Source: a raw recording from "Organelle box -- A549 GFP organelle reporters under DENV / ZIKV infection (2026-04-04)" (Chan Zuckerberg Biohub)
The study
Live A549 human lung adenocarcinoma cells, each well carrying one GFP-tagged organelle marker, are imaged in 3D every 6 h on a spinning-disk confocal in uninfected, Dengue-infected and Zika-infected wells, one well per condition for this marker.

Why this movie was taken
It is one of nine fields from Dengue well D5, part of a collection for comparing organelles across infection conditions; it was not chosen for what it shows. Left panel: GFP-tagged PEX3, a peroxisome marker, as the archive's maximum projection, which may not span the cells' whole depth; reduced in size, gamma 0.7, brightest parts may saturate. Right panel: label-free phase of the same field, one plane, reconstructed from brightfield. Scale 0.352 µm per pixel. Five frames, at 0, 6, 12, 18 and 24 h after the first; filming began a few hours after virus was added, exact delay and dose not given. No channel reports which cells are infected. Cells can move, divide or detach unseen between frames. Contrast is fixed; bleaching, drift and focus are uncorrected. Fields of one well may overlap and are not independent replicates.

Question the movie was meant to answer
Do the amount, brightness or distribution of the PEX3 signal, or the cells' number and shape, change over 24 h in a Dengue-exposed well, and how does this compare with the Zika and uninfected wells?

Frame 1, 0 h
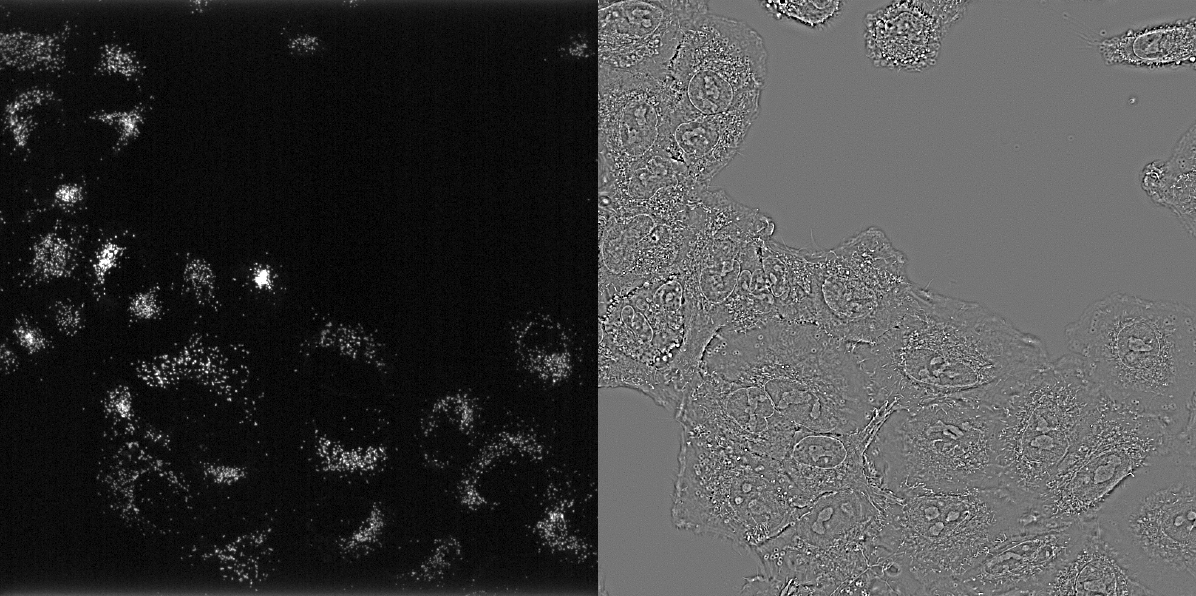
These A549 lung epithelial cells carry GFP on PEX3, a peroxisomal membrane protein that recruits PEX19 and its cargo of newly made membrane proteins, so each punctum is probably one peroxisome or a tight group. Peroxisomes break down very-long-chain fatty acids, help make ether lipids and handle hydrogen peroxide; they also carry some of the cell's MAVS, which relays viral RNA sensing into antiviral responses [PMC6695817]. Dengue replicates on remodelled ER membranes, and in other work its capsid protein binds PEX19 and infected cells lose peroxisomes, although whether that binding causes the loss is disputed [PMC8874546]. The experiment asks whether such a loss, or a redistribution, appears here over 24 h.

A few hours after virus addition, the cells look healthy: they form a flat, cohesive sheet with a free edge, a few cells lie apart, and nuclei and nucleoli are distinct. Smaller cells gather their peroxisomes beside the nucleus in a cap or crescent, probably along microtubules, while several large cells spread them in broad arcs or partial rings. One cell at the sheet's edge and another deeper in pack them into clusters bright enough to saturate. This variety could reflect cell shape, cell cycle or tag expression; without an infection marker, none of it can be assigned to Dengue, so this frame serves as the well's early reference.

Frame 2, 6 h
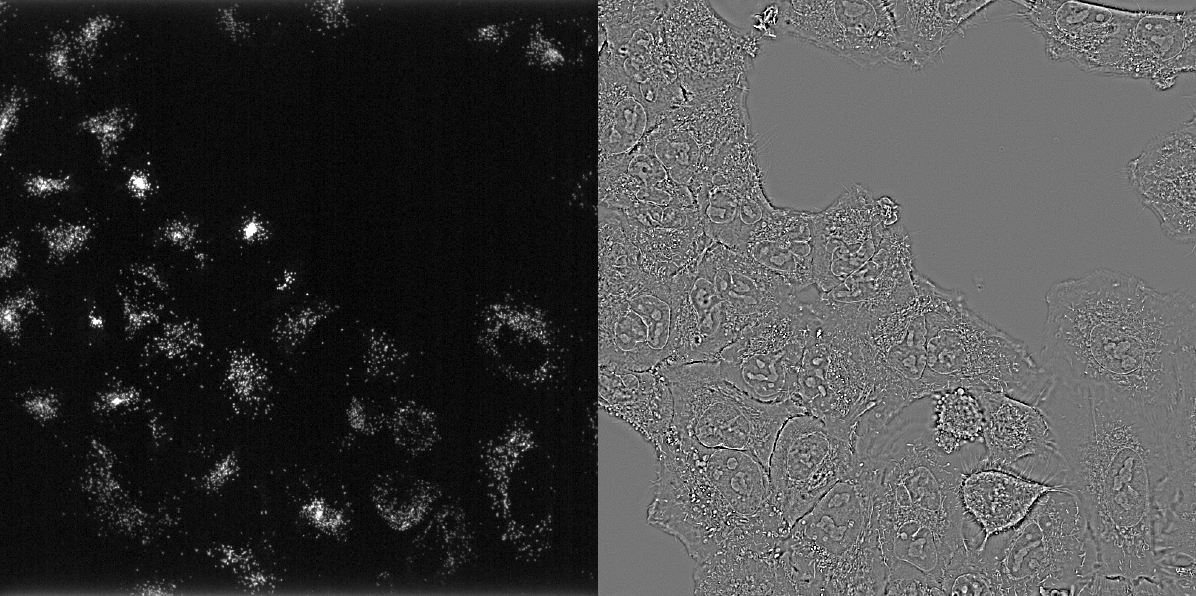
The peroxisome population looks intact, while the sheet has reorganised around it. Every region of cells still carries many discrete PEX3 puncta, and their number per area covered by cells is unchanged, so the peroxisome loss reported for Dengue elsewhere is not evident here. Two clusters near the free edge are now compact enough to saturate; the one right at the edge is probably in the same cell as at 0 h. The widest array of the earlier large cells can no longer be found; that cell may have moved, changed shape or divided, since six hours is too long to trace identities.

The epithelium is still motile: cells along the top now lie flat and joined where compact, isolated ones sat before, narrowing the open space through spreading, migration or division. Within the lower sheet, three neighbouring cells have contracted. One is a small body, about 17 µm across, covered in beads that resemble blebs and holding a single tight patch of puncta, so it may be dying. Beside it a compact cell keeps its peroxisomes scattered, and a sharp-edged cell with a drawn-out point and fine fibres keeps them in a crescent. These shapes could reflect division, migration, stress or death; with no infection marker, Dengue cannot be singled out.

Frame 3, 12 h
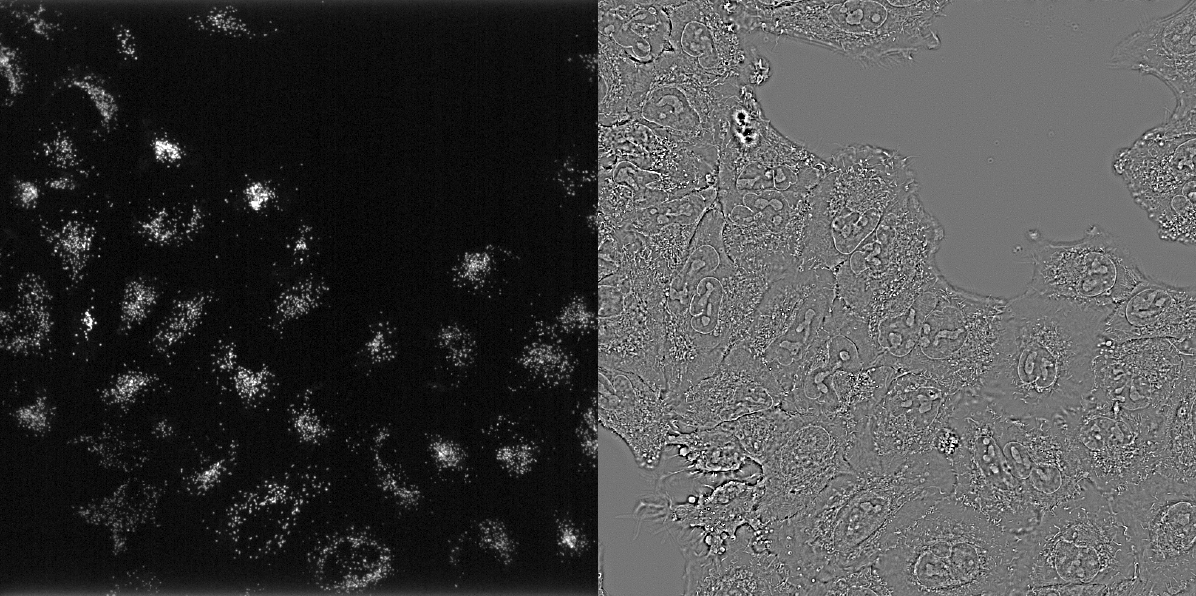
The cells keep a full complement of peroxisomes, and the two brightest clusters near the free edge, probably in the same cells as at 6 h, stay compact. One has loosened a little, its typical radius growing from about 2.8 to 3.5 µm, and the other barely changed; both still have saturated cores, and their summed signal rose, so tagged protein is not being lost there. Flattening or movement of the cell, or a focus change, could explain the slight spread. Most other cells still hold dense PEX3 groups, so no general loss has begun.

The sheet now extends into the open space on the right, where smaller cells with compact peroxisome caps replace the large cells that ringed their nuclei; migration or division could be responsible. The contracted cells seen at 6 h are gone from their places and flat neighbours lie there, but a granular remnant about 9 µm across, without a PEX3 cluster, sits near where the beaded cell was, so that cell probably died. A second dense pair of bodies lies on the upper margin of the sheet, perhaps debris. At the lower left edge, cells have pulled in, leaving ragged borders and thin retraction fibres. Their puncta are scattered and dim, possibly reflecting stress, early detachment or weak tag expression; Dengue remains unproven.

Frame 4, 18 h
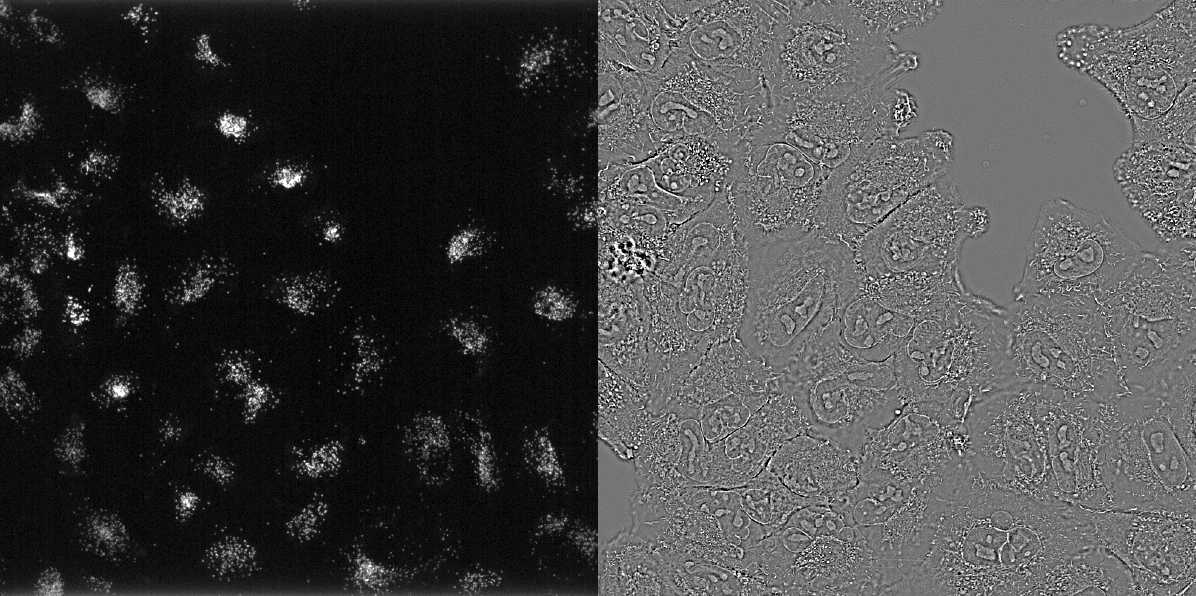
The epithelium is closing the open space, mainly from the left, and its peroxisomes travel with it. The two cells with the brightest PEX3 clusters, probably those followed since 12 h, have moved toward the gap while groups deeper in the sheet shifted little, so this is cell migration rather than image drift. Their clusters stay compact and bright, arguing against progressive loss of tagged protein there. Some cells at the margin end in rounded, granular lobes, perhaps protrusions or local retraction.

At the lower left, flat, joined cells replace most of the ragged edge. The earlier retraction was therefore local and either reversed or was covered by neighbours; spreading cell death is unlikely. Nearby, one cell now has a bright PEX3 core where an elongated group lay, possibly perinuclear gathering or a different cell.

A coarse, dark granular body has appeared near the left border, possibly a dying cell or remnant. Most cells still hold abundant puncta, so no field-wide peroxisome loss is evident by 18 h.

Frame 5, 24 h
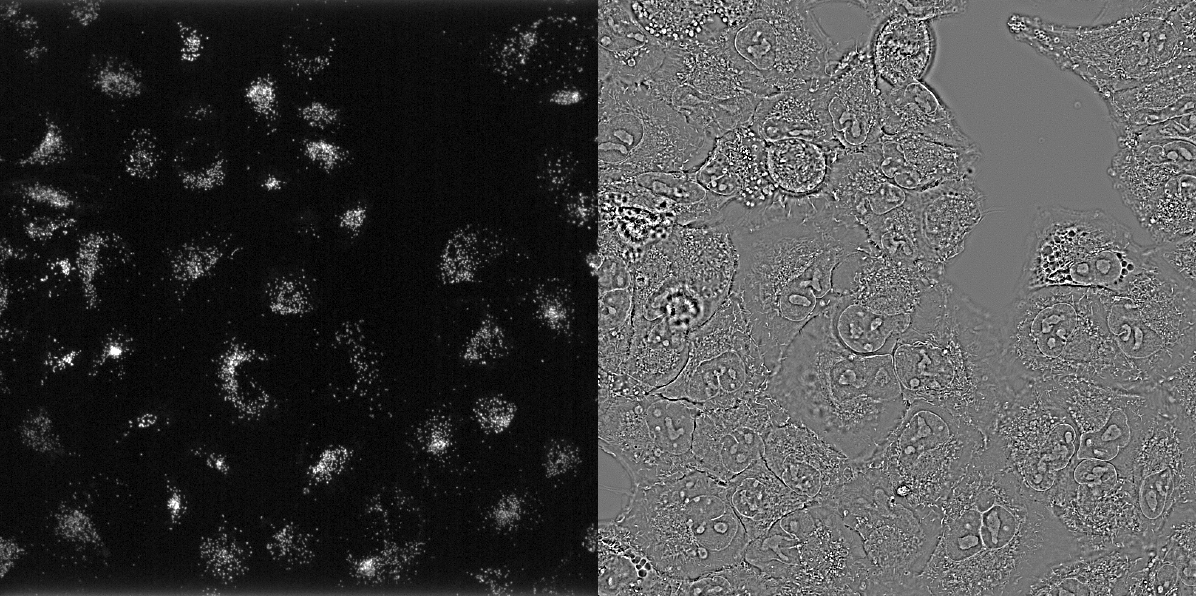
The cells reach 24 h with abundant peroxisomes, so this field shows no general PEX3 loss; summed signal per area covered by cells is about 15% below its 0 h level, too small to separate from spreading, bleaching or focus within this field. The bright clusters near the gap, probably in the same migrating cells, have moved about 15 µm further toward it and have now clearly loosened, losing most of their saturated cores. The left margin is now smoother and flatter, so the lobes seen at 18 h were probably transient protrusions or retractions.

Two cells near the upper margin have rounded up with sharp, thick borders and lost their distinct nuclei. Both hold their PEX3 mainly in a crescent along one side, dense in one and sparse in the other. Mitotic rounding is likely, and a faint band across the sparser cell could be its chromosome plate, although no DNA is labelled and early detachment remains possible.

Across the gap, one cell has filled with coarse vesicles, and its compact peroxisome cluster has spread from about 4 to 6 µm in typical radius while losing little total signal. The vesicles look less dense than the cytoplasm, opposite to the nucleoli, so fluid-filled vacuoles are more likely than lipid droplets. A second vacuolated cell lies at the lower left corner. Stress or infection could do this, but unmarked cells prove neither. Near the left border, coarse granular material persists and a second such body has appeared, suggesting local cell death or debris.

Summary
Peroxisomes handle fatty acids and hydrogen peroxide and carry some MAVS for antiviral signalling; PEX3 helps build their membrane. In these A549 cells, PEX3 puncta stayed abundant for 24 h while the epithelium rearranged around them. At 0 h a cohesive sheet bordered a wide open space, with peroxisomes gathered beside nuclei in smaller cells and spread in broad arcs in several large ones. By 6 h flat cells occupied the upper margin and three cells lower in the sheet had contracted; by 12 h flat cells lay there, with a granular remnant where one beaded cell had probably died. At 12 h the lower left edge had retracted, but by 18 h joined cells covered most of it. Cell cover rose from about two thirds of the field at 0 h to over 90% at 24 h. From 12 to 24 h the gap narrowed, mainly from the left, as two cells with bright perinuclear clusters, probably the same pair throughout, advanced toward it. By 24 h two cells had rounded, two held vacuoles, and granular bodies near the left border, the first seen at 18 h, suggested further local death or debris. Migration clearly contributed; division probably did.

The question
The movie answers this partly. PEX3 signal per area covered by cells fell about 15% from 0 to 24 h. Two uninfected fields fell about 7% and 12%, a second Dengue field 17%, and two Zika fields 0% and 17%, so the loss is small and does not separate the conditions. Later frames contain more peroxisome groups and more cells, as in the uninfected fields, but migration into view and division cannot be separated. Individual cells changed distribution: the brightest pair of clusters near the gap stayed compact and partly saturated to 18 h and loosened clearly only by 24 h, and one vacuolating cell's cluster spread in the same interval. Dispersal, less tagged protein, bleaching or focus could explain the loosening. Cell shape changes were local and often transient, and contracted or rounded cells also appear without virus. Infected cells are unidentified, each condition is one well and fields may overlap, so no Dengue effect can be claimed, nor a loss confined to a few cells excluded.

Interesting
1. The vesicle-filled cell across the gap spread its peroxisomes by 24 h while keeping most of its PEX3 signal. Fluid vacuoles, likelier than lipid droplets, may have pushed them apart, or stress or infection may have driven both. Vacuolated cells also appear at 24 h in another Dengue field and in Zika fields, but were not recognised in the two uninfected fields; so few cells make this only a lead. ER, lysosome and lipid-droplet dyes with viral antigen staining, counted across wells, would test it.

2. The two advancing cells apparently kept tight perinuclear clusters for many hours. Peroxisome packing may be a persistent cell property, set by microtubules or tag expression; identity across 6 h gaps is only probable. Imaging every few minutes, with centrosome labelling and brief nocodazole treatment, would test this.

3. Both rounded cells at 24 h held their peroxisomes mainly in a crescent on one side. In other dividing mammalian cells, peroxisomes gather at both spindle poles and are shared equally [PMC2633614]. If these cells are mitotic, a one-sided crescent could mean unequal sharing, or the projection may miss peroxisomes at other depths. Unequal inheritance is a guess. DNA labelling and full-depth imaging through division, counting puncta per daughter, would decide.

